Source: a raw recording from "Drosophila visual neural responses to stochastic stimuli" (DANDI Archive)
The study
The authors alter ion channel expression in single cell types of the fly motion-detection circuit and ask how the timing of excitatory and inhibitory inputs relates to the speed tuning of the direction-selective T4 (light edges) and T5 (dark edges) cells. T4 receives excitation from Mi1 and Tm3 and inhibition from Mi4 and the amacrine cell CT1.

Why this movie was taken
It is one of many recordings, from control and manipulated flies, collected to measure visual responses of circuit neurons; it was not chosen for what it shows and may be uneventful. Two-photon imaging (930 nm) of Tm3 neurons in the optic lobe of a living female Drosophila melanogaster expressing the bacterial sodium channel NaChBac in Tm3. GCaMP6f brightens as calcium rises. One grey fluorescence panel; no structures are labelled. 195 frames, 0 to 59.69 s, each averaging 4 raw frames (363-1142 of 11577) at a stated 13 Hz, about 0.31 s per frame, so faster changes are blurred. Visual stimuli were used, but their content and timing in this clip are not stored. Scale not recorded; orientation may be rotated or mirrored. Stored frames appear motion-corrected (possible black margins and jumps); 1 px smoothing, fixed contrast, 2x enlargement, no bleaching correction. Horizontal stripes or uniform flicker are probably stray stimulus light.

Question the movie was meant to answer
Does fluorescence in Tm3 neurons change over the minute in this fly, and if so where, when and how?

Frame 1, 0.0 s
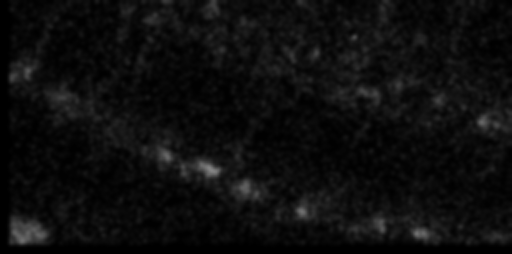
Tm3 neurons are columnar cells of the fly medulla. In other work, each sends a fine process down through the medulla, with arbors in several layers, and continues to the lobula. Light hyperpolarises photoreceptor-driven L1 cells, which then release less inhibitory glutamate, so Tm3 depolarises at brightening. Calcium enters its terminals, and acetylcholine released in layer M10 helps excite T4. Neighbouring columns view neighbouring points in space, so a moving edge should activate them in sequence. Here Tm3 also carries NaChBac, a slowly inactivating voltage-gated sodium channel that should boost or prolong depolarisation, although it can also provoke compensation. The experiment asks whether this changes Tm3's visual responses, and so the excitation available to T4.

At this moment GCaMP6f is dim in most of the arbor. The strongest signal sits in a row of separate swellings, spaced as expected for varicosities of repeated columns within one layer; a fainter, patchier band lies across a dark gap crossed by hints of thin neurites. The rows are probably two Tm3 arbor layers, but which ones cannot be assigned. The compact mass at the edge could be a soma or a clipped arbor. Brightness mixes resting calcium with GCaMP6f amount and focus, so one frame cannot show which swellings are active.

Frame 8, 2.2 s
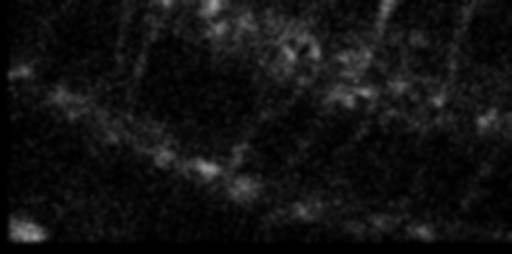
Tm3 neurons across the imaged columns fired one shared calcium transient. Between 0 and 0.3 s the varicosities in both arbor layers brightened together, stayed high at 0.6 s, lost a large part of that signal by 1.2 s, and then declined more slowly. Far columns peaked at 0.3 s and fell first; columns nearer the compact mass peaked at 0.6 s. The mass itself brightened by about half, peaking at 0.6 to 1.2 s and still raised at 2.2 s. A delayed, slow rise of this kind suits the calcium of a cell body, so the mass is probably a responding soma rather than unrelated tissue. The different time courses of mass and terminals argue against stray light or a simple focus shift.

A broad or fast brightening, relayed through L1, would probably depolarise many columns at once and open voltage-gated calcium channels at their terminals. The one-sample lead of the far columns hints at a very fast sweep toward the mass, but is at the limit of the sampling. A spontaneous NaChBac-driven event cannot be excluded without stimulus timing.

The thin neurites linking the layers also lit up and faded less steeply than the swellings, perhaps reflecting slower calcium clearance. By 2.2 s the row of separate swellings is near its starting level, while the patchier layer remains elevated. NaChBac could prolong this tail, but GCaMP6f decay also contributes.

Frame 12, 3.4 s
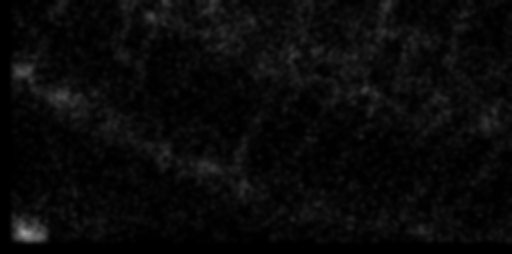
Tm3 neurons are clearing calcium in both arbor layers, with no new response. GCaMP6f falls most between 2.2 and 2.8 s, then more gradually, and by 3.4 s the patchier layer has nearly merged into the background. The compact mass declines too, but far more slowly, losing about a seventh of its brightness while most terminals lose half or more. That difference makes lost focus or excitation unlikely and again suits slow clearance from a soma. Probably the voltage-gated calcium channels have mostly closed while pumps and exchangers remove the remaining calcium; a darkening stimulus, which would hyperpolarise Tm3 through L1, could hasten this.

The row of swellings drops well below its 2.2 s level, so the "starting level" in my last note was probably not rest: those terminals may have begun with residual or tonic calcium, or the first sample may already include the start of the response. The columns also differ: swellings at the end of the row on the compact mass's side dim little, whereas middle and far ones fade strongly. The end swellings responded strongly too, but had already returned close to their resting level by 2.2 s, so this is faster recovery rather than weaker drive. Linking neurites remain only faintly visible. Whether NaChBac lengthened this decay cannot be judged without a control fly.

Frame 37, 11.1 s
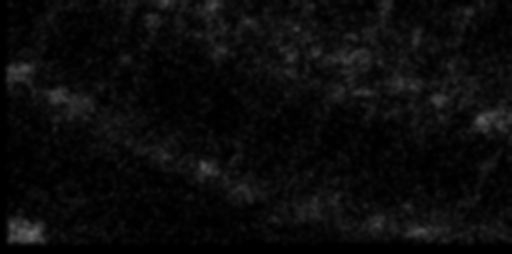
Tm3 neurons stay quiet until about 8.6 s, and then calcium creeps up weakly in the columns farthest from the compact mass, unlike the strong shared transient at the start. The far varicosity of the patchier layer is slightly brighter from about 8.9 s and sits at a little under twice its resting signal from 9.8 to 11.1 s, roughly a fifth of its first response. A thin neurite leading into that layer comes faintly into view at 9.8 s. By 10.5 to 11.1 s a patch nearer the middle of the layer and swellings at the far end of the other row are slightly brighter too.

Signal in both layers at the same end suggests weak depolarisation shared within the same columns. A faint or gradual local brightening, or the surround of a light edge not yet over these columns, could produce this through L1. The later patches hint at spread toward the middle, but changes this small cannot establish a sweep. Spontaneous NaChBac-driven activity is also possible. The tissue shifted around 9.8 s, so focus may contribute there, although the signal persists after the tissue settles, which favours calcium.

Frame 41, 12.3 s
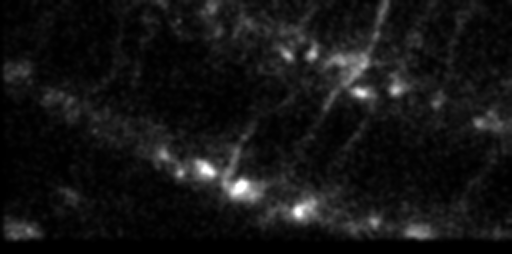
Tm3 neurons are now responding column after column, which fits a light edge travelling across the part of visual space these columns view. In the row of swellings, GCaMP6f rises first toward the end farthest from the compact mass, from 11.4 s. By 11.7 s two middle swellings are bright, by 12.0 s the next one toward the mass has joined, and at 12.3 s that front is still strengthening while the swelling behind it begins to dim. The patchier layer recruits varicosities in the same direction, apart from one far varicosity that has barely joined, and linking neurites brighten, so depolarisation probably engages both arbors of each column. Terminals would then deliver excitation to T4 in sequence.

This ordered recruitment makes uncoordinated NaChBac-driven firing less likely. Swellings ahead of the front, near the compact mass, stay at rest. The mass looks dimmer around 11.7 s only because tissue movement carries part of it out of view. The neurite beside the middle swellings rises within one sample of them but is still strengthening at 12.3 s when its nearest swelling has almost levelled off, perhaps because of weaker or slower calcium entry.

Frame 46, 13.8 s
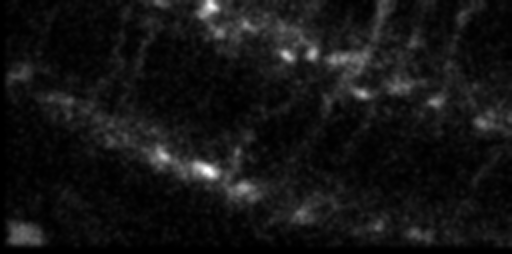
Tm3 activity has reached the columns nearest the compact mass, and the wave is now subsiding. In the row of swellings, the varicosity that joined last strengthens to a peak around 12.9 to 13.2 s, along with its neighbour toward the mass, while those behind it fade. At 12.9 s the diffuse stretch beyond them and the same end of the patchier layer brighten almost together, so columns there were recruited within about a frame. Faint neurites there also appear, again suggesting that whole columns are depolarised.

By 13.8 s GCaMP6f has fallen in most terminals while the mass stays bright, which favours calcium clearance over lost focus. The tissue shifted near 12.9 s, so part of that rise may be positional, but simultaneous fading behind the front supports a moving edge. Behind that front, a few far varicosities of the patchier layer brighten again: one climbs from 12.6 to 13.5 s, nearly doubling its signal, and is still high at 13.8 s. That is a late response rather than slow clearance, perhaps to renewed drive in those columns; NaChBac's contribution remains untestable here.

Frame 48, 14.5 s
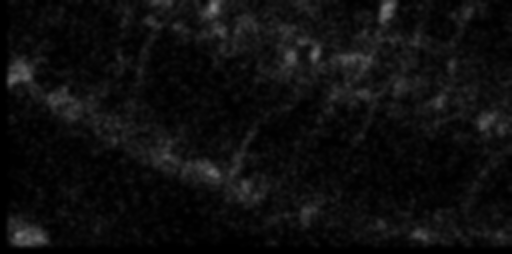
Tm3 neurons are returning toward rest across most columns after the wave. In the row of swellings, the middle varicosities that were brightest lose most of their GCaMP6f signal within 0.7 s, and the patchier layer fades over the same interval. Calcium entry has probably stopped there, leaving extrusion and dye unbinding to set the decay. Such a quick fall gives no sign of a long calcium plateau from NaChBac, although a control would be needed to judge modest prolongation. Most far varicosities I noted as responding late now dim too, so their drive was brief.

Only the cluster at the row's extreme end, nearest the compact mass, brightens, most clearly by 14.5 s. The swellings next to it do not, and the mass dims slightly, so neither a response of those last columns nor a shared focus change is established. A neurite above the patchier layer and a linking neurite stay traceable while their terminals fade, again fitting slower calcium clearance in thin processes.

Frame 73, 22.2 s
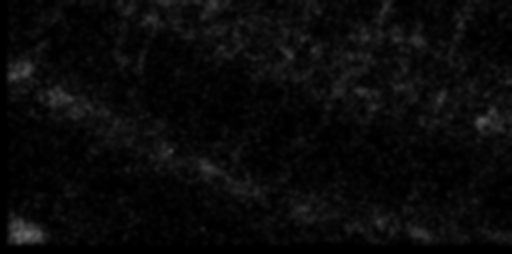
Tm3 neurons complete their return to a low-calcium state and then stay quiet. Most of the remaining GCaMP6f signal is lost between 14.5 and 15.4 s in both arbor layers, and the linking neurites fade with it, becoming barely detectable over the next few seconds. The cluster at the row's extreme end dims too, but it flickers up again for a sample at 16.0 s and, with the swellings next to it, at about 17.5 s. Nothing else in either layer changes then, so its brightening at 14.5 s may have been a similar flicker, from slight focus changes or local activity, rather than the wave's last columns.

From about 16 to 22 s no columns are recruited in order. A pair of varicosities in the patchier layer waxes and wanes weakly, within the frame-to-frame variation. Probably no effective brightening reached these columns, so little calcium entered their terminals. NaChBac can increase spontaneous activity in other neurons (PMC12487611); none is evident here, though brief or small events could be missed. The faint row that persists probably reflects resting calcium and indicator abundance.

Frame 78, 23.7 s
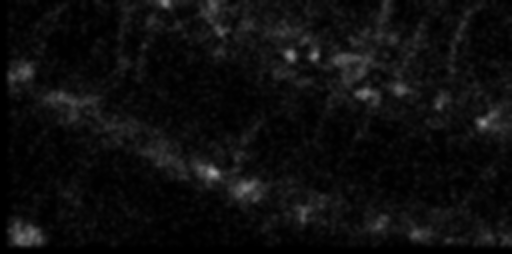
Tm3 neurons across many columns depolarise again, almost together, ending the quiet period. GCaMP6f stays low through 23.4 s, then by 23.7 s two middle swellings of the row and several varicosities in the patchier layer brighten within a single sample, while linking neurites come into view on both sides of the patchier layer. Calcium is therefore probably entering several arbors of the same cells at once. The compact mass hardly changes, which argues against stray light, although a small focus shift could sharpen the thin neurites.

The onset resembles the shared transient at the start more than the column-by-column wave. A broad or fast brightening through L1 would explain it; synchronous NaChBac-driven firing is possible but would need coupling or common input. The farthest varicosity of the patchier layer is already brighter from 23.1 s, perhaps recruited early, but it fluctuated before. The row's end nearest the mass responds little, so drive may be weaker there or yet to arrive.

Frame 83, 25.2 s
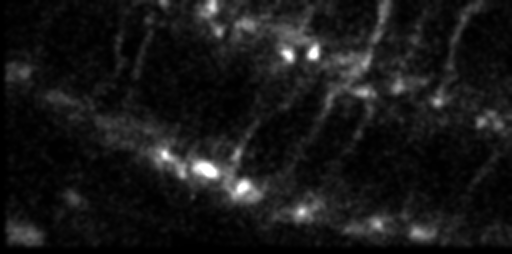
Tm3 neurons undergo a strong calcium transient that recruits most imaged columns but not all at once. Middle varicosities of both arbor layers brighten sharply by 24.0 s. The row's stretch toward the compact mass and the matching end of the patchier layer are already rising then and complete their rise by 24.3 to 24.6 s, so their lag is no more than about one sample; they then fade by 24.9 s. Columns at the far end clearly rise later: most reach their strongest around 24.9 s, and the farthest still hold or gain signal at 25.2 s. The farthest varicosity dims between 23.7 and 24.3 s before this late rise, so its earlier glow was not early recruitment.

The late far end could reflect an edge moving opposite to the previous wave, which would cross the mass's side first; the slight lead of the middle is too close to the sampling to exclude that. A broad stimulus with unequal drive or delay also remains possible. Linking neurites peak near 24.6 to 24.9 s and outlast many terminals' decline, again consistent with slower calcium entry or clearance there. The mass does not brighten, so stray light is unlikely. NaChBac's part cannot be separated.

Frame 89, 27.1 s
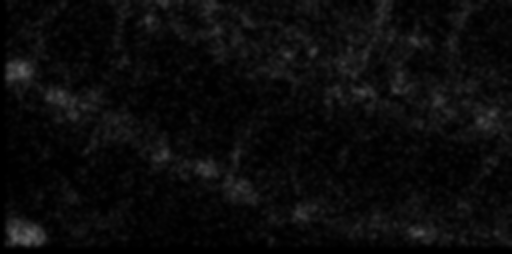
Tm3 neurons clear calcium from both arbor layers, ending the transient without a second response. The middle swellings lose much of their GCaMP6f signal between 25.2 and 25.8 s, then decline more slowly toward the background by 26.8 s. The last-recruited far-end columns also fade last: their varicosities in both layers stay prominent through 25.5 s and fall mainly between 25.8 and 26.8 s. This lag supports genuinely later drive or slower calcium handling there, but does not distinguish a moving edge from a broad stimulus with unequal delays.

The neurite beside the middle swellings again dims more gradually than they do. Calcium entry has probably stopped, leaving extrusion and dye unbinding; no long NaChBac-driven plateau is evident, though modest prolongation would need a control.

At 27.1 s the cluster at the row's extreme end brightens slightly while the mass and the neighbouring swellings do not change. A rise in this one place, seen in a single sample, is more likely a flicker than new recruitment.

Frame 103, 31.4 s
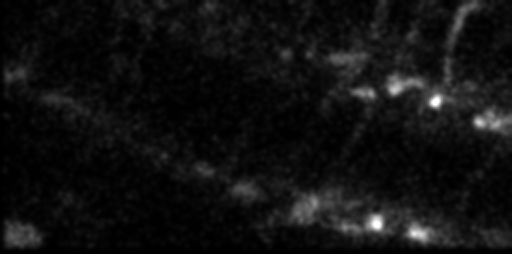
Tm3 neurons stay near rest until 31.1 s, and then the columns farthest from the compact mass depolarise abruptly. By 31.4 s, within a single 0.3 s sample, GCaMP6f rises strongly in discrete varicosities at that end of both arbor layers. A neurite entering the patchier layer lights up, and a fainter one appears across the gap. Calcium is therefore probably rising in several compartments of the same columns, consistent with depolarisation spreading through each cell.

The middle swellings brighten only modestly, and the row's end near the mass does not join. This spatial pattern resembles the far-end onset at 11.4 s, which began the sweep toward the mass, so a light edge entering the same part of visual space is plausible. A stationary local brightening or NaChBac-driven firing confined to these columns would look the same so far. The tissue shifts slightly sideways, so focus may sharpen some neurites but cannot easily explain such a large rise in both layers.

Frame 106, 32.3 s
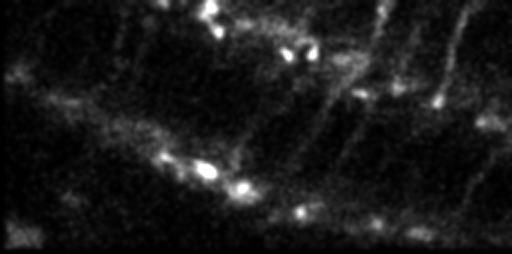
Tm3 neurons now pass activity from the far columns toward the compact mass, which makes the stationary or confined event I left open at 31.4 s unlikely. By 31.7 s GCaMP6f rises sharply in the middle swellings of the row and in a pair of varicosities in the patchier layer, while far terminals are still bright. By 32.0 s the patchier layer's varicosities nearer the mass join. By 32.3 s the row's next swelling and the diffuse stretch beyond it strengthen as far terminals fade. The mass does not brighten, so calcium entry is the likelier cause.

The direction matches the wave at 11.4 to 13.2 s, but the half-rise travels from the same swelling, beyond the middle on the far side, to the mass-side stretch in about 0.6 s rather than 1.2 s. A light edge moving about twice as fast, relayed through L1, would explain this and give T4 its excitation over shorter intervals between columns; a different direction of motion across the columns could also contribute. Successive far columns are barely resolved at this sampling.

Linking neurites in far columns again outlast their terminals' peak. Rapid terminal fading still shows no obvious NaChBac plateau.

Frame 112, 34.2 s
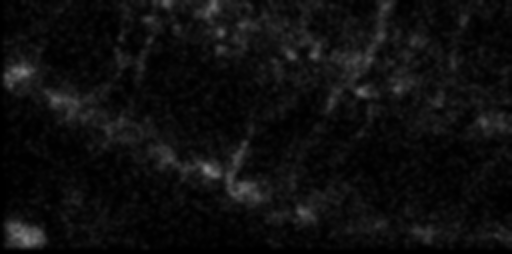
Tm3 neurons finish the fast wave at the columns nearest the compact mass and then clear calcium, with a second, smaller response on the way. At 32.6 s the diffuse stretch of the row strengthens toward that end, and faint linking neurites appear beside it, so whole columns there are probably depolarised. Far terminals are already fading, which supports the same direction of travel as at 32.3 s.

The middle swellings hold their GCaMP6f signal until about 32.6 to 32.9 s, then fall steadily. At 33.5 s, however, two or three varicosities in the middle of the patchier layer brighten again, one from 60 to 94 on the display scale, and two swellings across the gap pause in their decline. This brief rebound suggests renewed drive to a few columns. By 34.2 s most terminals are dim. The neurite beside the middle swellings peaks with them at 32.6 s but fades a little more slowly and is still traceable at 34.2 s, again fitting slower clearance in thin processes.

The mass brightens by about a quarter at 32.6 to 33.5 s, after the wave arrives, and stays raised at 34.2 s. As in the first transient, a delayed soma response is plausible, though focus could contribute. The cluster at the row's extreme end is brightest at 33.8 s, but it flickers at rest too, so late recruitment is not established.

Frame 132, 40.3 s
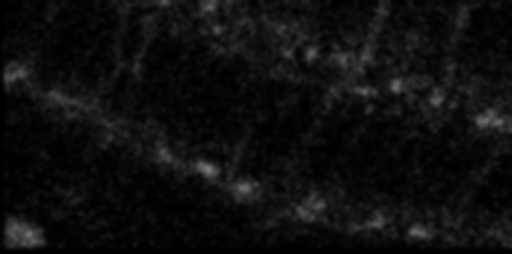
Tm3 neurons finish clearing calcium, rest for several seconds, and then begin a weak rise in many columns. Most residual GCaMP6f signal is lost between 34.2 and 34.8 s, with a faint remainder in the patchier layer until about 36 s. The lingering neurite beside the middle swellings is already faint by 35.1 s, so its slower decay outlasts the terminals by less than a second. Activity then stays low to about 38.8 s, apart from a flicker at the row's extreme end near 38 s, with no sign of repetitive NaChBac-driven firing at this sampling.

From 39.1 s single varicosities brighten slightly, and at 39.7 to 40.0 s the far varicosity of the patchier layer climbs to about twice its resting level, with its neighbours and the far swellings of the row close behind. By 40.3 s discrete varicosities from the middle to the far end of both layers are at about twice rest or a little more, still only about a sixth of the rise in a strong response in the middle columns, while the row's end near the mass does not clearly join. The mass changes little, which favours calcium entry over stray light. The slight lead of the far end could mark the approach of a light edge, a gradual brightening or weak spontaneous drive. The neurite near the middle swellings rises by a similar proportion, so no lag behind the terminals is resolved.

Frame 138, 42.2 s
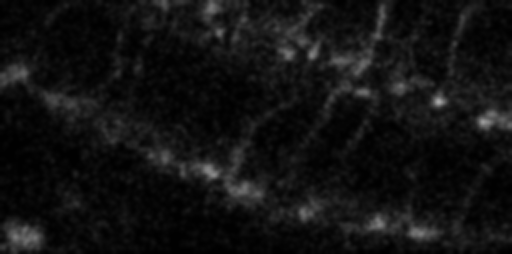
Tm3 neurons generate one of the strongest calcium transients so far and largely clear it within 2 s. GCaMP6f rises steeply by 40.6 s in the middle and far swellings of the row and in the patchier layer's middle varicosities. By 40.9 s the diffuse stretch and the patchier layer nearer the compact mass are strongly recruited, one sample after the middle. Far columns take part but more weakly: the far swellings of the row reach about three fifths of their strongest response so far, the farthest varicosities of the patchier layer only a third.

The middle and far row lead the mass's side by only 0.2 to 0.3 s, which fits either a very fast edge moving toward the mass or a broad brightening with unequal drive or delay. The mass brightens by about a third, but only at 41.2 to 41.5 s, after the terminals have peaked, again as a slow soma would; this lag argues against stray light.

Most terminals fade between 41.2 and 42.2 s, giving no obvious NaChBac plateau even after this strong response. Linking neurites remain traceable across the gap and outlast terminals slightly. Far terminals in both layers brighten again at the end, while the middle still fades, so a second, local calcium rise may be starting there.

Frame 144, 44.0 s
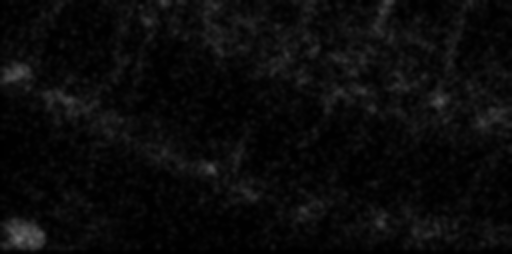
Tm3 neurons in the columns farthest from the compact mass now respond a second time, while the middle and mass-side columns recover. GCaMP6f climbs in the patchier layer's far varicosities from 42.2 to a peak at 42.8 s, and the row's far swellings strengthen with them as its middle swellings dim. Opposite changes in different columns, with no rise in the mass, favour calcium entry over the focus shift.

These far columns also took part in the transient at 40.9 s. The far swellings of the row now repeat that response at about the same size, and the far varicosities of the patchier layer exceed it, whereas the middle of the row stays silent. This is therefore a new, local response rather than one long delay. A patch near the middle of the patchier layer peaks at 42.5 s, one sample before the far varicosities, which hints at activity moving away from the mass; a light edge travelling that way or a separate local brightening could explain it.

Far terminals lose most of their signal between 42.8 and 43.7 s, nearing rest by 44.0 s, again without an obvious NaChBac plateau. The neurite entering the far varicosity brightens with it and is back near rest by 43.7 s, so here it does not clearly outlast its terminal.

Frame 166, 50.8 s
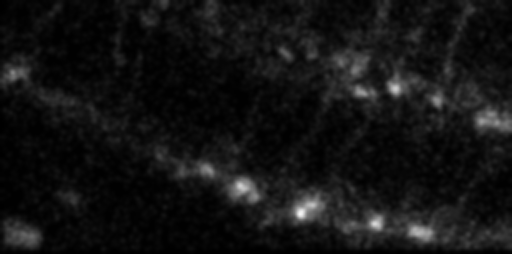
Tm3 neurons rest for about five seconds and then depolarise in order from the far end toward the middle columns. GCaMP6f stays low in both arbor layers from 44.6 to 49.5 s, with no column recruited and no repetitive NaChBac-driven firing at this sampling. Far terminals of both layers begin to rise weakly at 49.8 s; by 50.5 s the far swellings are bright, and by 50.8 s the next ones toward the middle have joined, so that at least four discrete swellings of the row and the matching varicosities of the patchier layer are lit. Faint neurites cross the gap, and the neurite entering the far varicosity strengthens, so calcium is probably rising in several compartments of the same cells.

The row's stretch toward the compact mass has not joined. Recruitment from far to middle over about half a second fits a light edge heading toward the mass, as at 31 to 32 s, better than a broad brightening. The mass holds steady, which argues against stray light or a focus change. A faint spot beside it brightens with the terminals, as it did in earlier responses, so it probably belongs to a responding Tm3 process.

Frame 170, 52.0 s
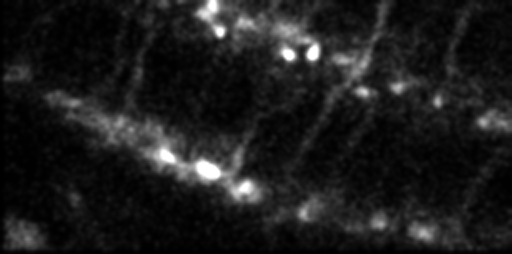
Tm3 activity has shifted from the far columns to the middle and mass-side columns, so those I noted as not joining at 50.8 s were delayed rather than unresponsive. By 51.1 s GCaMP6f jumps in the middle swellings of the row and their counterparts in the patchier layer, while the diffuse stretch toward the mass begins to rise. Far swellings then fade, and the mass does not brighten, which favours calcium entry.

This direction fits a light edge moving toward the mass. However, the middle and mass-side terminals rise in two steps: they climb only slowly from 51.1 to 51.7 s, then jump together in both layers at 52.0 s. The farthest terminals, which had been falling, brighten again at 51.7 s, one sample before that jump. A second brightening, either crossing the columns very fast toward the mass or reaching many of them nearly at once, could explain this; renewed NaChBac-driven depolarisation is also possible.

Several linking neurites appear at 51.1 s together with nearby middle terminals, so any lag of neurites behind terminals is not constant, although a small focus shift may sharpen them.

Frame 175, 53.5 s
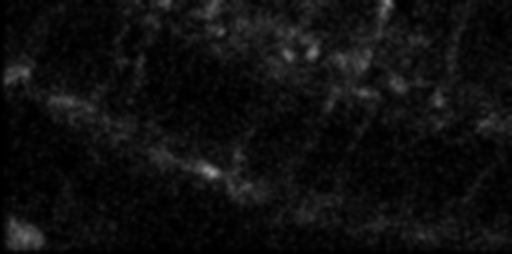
Tm3 neurons hold their response briefly, then clear calcium from both arbor layers. GCaMP6f in the middle swellings stays high through 52.3 s and drops most steeply between 52.6 and 53.2 s. By 53.5 s most of the row is close to background except its largest swelling, which started brightest, while the middle of the patchier layer still holds about twice its resting signal. Far swellings of the row are already dimming at 52.3 s. Middle columns and the diffuse stretch toward the compact mass then decline nearly together, rather than in sequence. This fits the second brightening shared by many columns that I suggested at 52.0 s better than an edge still travelling slowly toward the mass. The quick fall again shows no obvious NaChBac plateau.

Several varicosities from the middle to the far part of the patchier layer brighten again at 52.6 s and persist to about 53.2 s, with the neurite entering the far one. The matching swellings of the row do not join, so this is a small late response in part of the arbor or a separate set of cells, although focus could contribute. The cluster at the row's extreme end brightens slightly at 52.9 to 53.2 s, but such flickers also occur at rest, and the mass hardly changes.

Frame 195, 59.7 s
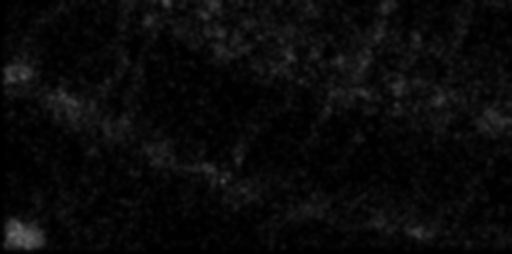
Tm3 neurons finish clearing calcium and then rest until the recording ends, apart from one small response. The largest middle swelling of the row loses most of its excess GCaMP6f signal between 53.5 and 54.5 s. So do the pair of varicosities in the patchier layer and the neurite entering its far end. The compact mass stays bright and resting levels match those early in the minute, which favours calcium removal over lost focus or bleaching.

At 56.0 s a middle swelling of the row and several varicosities in the middle of the patchier layer brighten weakly together, with a linking neurite between them, and fade within about 0.6 s. Its peak is roughly a sixth of the strong responses in the middle swelling. Because both layers join, it is probably a brief, weak depolarisation of a few columns, from faint visual drive or spontaneous activity; which one cannot be told. Otherwise no columns are recruited from 54.5 s onward. The far swelling visible at 59.7 s lies within its resting fluctuation, and NaChBac drives no obvious repetitive firing.

Over the minute, then, Tm3 calcium changes as brief transients separated by quiet periods: some sweep from far columns toward the mass, others recruit many columns nearly together, and one reaches the far columns last. Visual drive explains the ordered sweeps best, but NaChBac's effect needs stimulus timing and control flies.

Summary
Tm3 neurons relay light increments through the columns of the fly medulla. In other work, brightening relieves L1 inhibition, Tm3 depolarises and its terminals excite T4. Here GCaMP6f reports calcium in two rows of varicosities, probably two Tm3 arbor layers, joined by thin neurites.

Calcium rose in six main episodes separated by quiet periods. At 0.3 to 0.6 s most columns responded together. From 11.4 to about 13.2 s, after a weak far-end rise from about 9 s, activity passed from the columns farthest from the compact mass toward it. At 23.7 to 25 s middle and mass-side columns rose within about one sample of each other, and the far end followed. From 31.4 to 32.6 s activity again swept toward the mass, about twice as fast, and a few middle columns rebounded at 33.5 s. At 40.6 to 40.9 s most columns responded, mass side last, and far columns responded again alone at 42.8 s. From 49.8 to 51 s activity moved from far to middle columns, and a second rise came at 52.0 s. Terminals fell to half about 0.7 to 1 s after their peaks and were quiet by 54.5 s, except for a weak response at 56.0 s. Moving or broad brightening probably drove the main episodes.

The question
Yes: Tm3 fluorescence changes repeatedly, in discrete varicosities of both layers and in their linking neurites. The movie answers where and when clearly, to about 0.3 s. It answers how only partly. Resting levels at 27.1 and 59.7 s contrast with activity at 13.8 and 42.2 s, and they do not drift, so bleaching is minor. Matching rises in both layers and opposite changes in different columns favour calcium over stray light. The mass is not a silent reference: it brightens slowly after several episodes, most after the first, so it is probably a soma.

A second fly, with a different manipulation (calcium-channel knockdown in Mi1) and recorded over the same frame numbers, shows six episodes with nearly the same spacing, every interval within about 0.7 s of this fly's. That strongly suggests one shared stimulus programme rather than NaChBac-driven timing. It is not a control for NaChBac. The one control fly examined showed a different activity rhythm, probably under another stimulus, so NaChBac's effect is still unknown.

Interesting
1. Column order varies. The episodes at 11.4 and 31.4 s, and the start of that at 50 s, swept toward the mass, whereas near 24 s the far end came last. In the second fly, too, the direction of recruitment changes between episodes. Edges moving in different directions or at different speeds would explain this; unequal delays or separate local brightenings remain possible. I am fairly confident of the order, less so of the cause. Mapping each column's receptive field and aligning responses to stimulus records would test it.

2. Linking neurites rise within about one sample of neighbouring terminals and often outlast them, by 0.1 to 0.6 s beside the middle swellings, but not always (43.7 s). Calcium clearance may be slower there. Confidence is low to moderate, because the difference is close to the sampling and focus affects thin processes. Faster volumetric imaging with a calcium-insensitive second label would help.

3. Terminals fall quickly and show no obvious repetitive firing, despite NaChBac. In Kenyon cells NaChBac can even lower excitability through compensation (PMC12487611); compensation, weak expression or strong inhibition could restrain it here, or its effect may be subtle. Confidence is low for any cause. Control flies shown the same stimulus, Tm3 voltage recordings and channel staining would distinguish these.

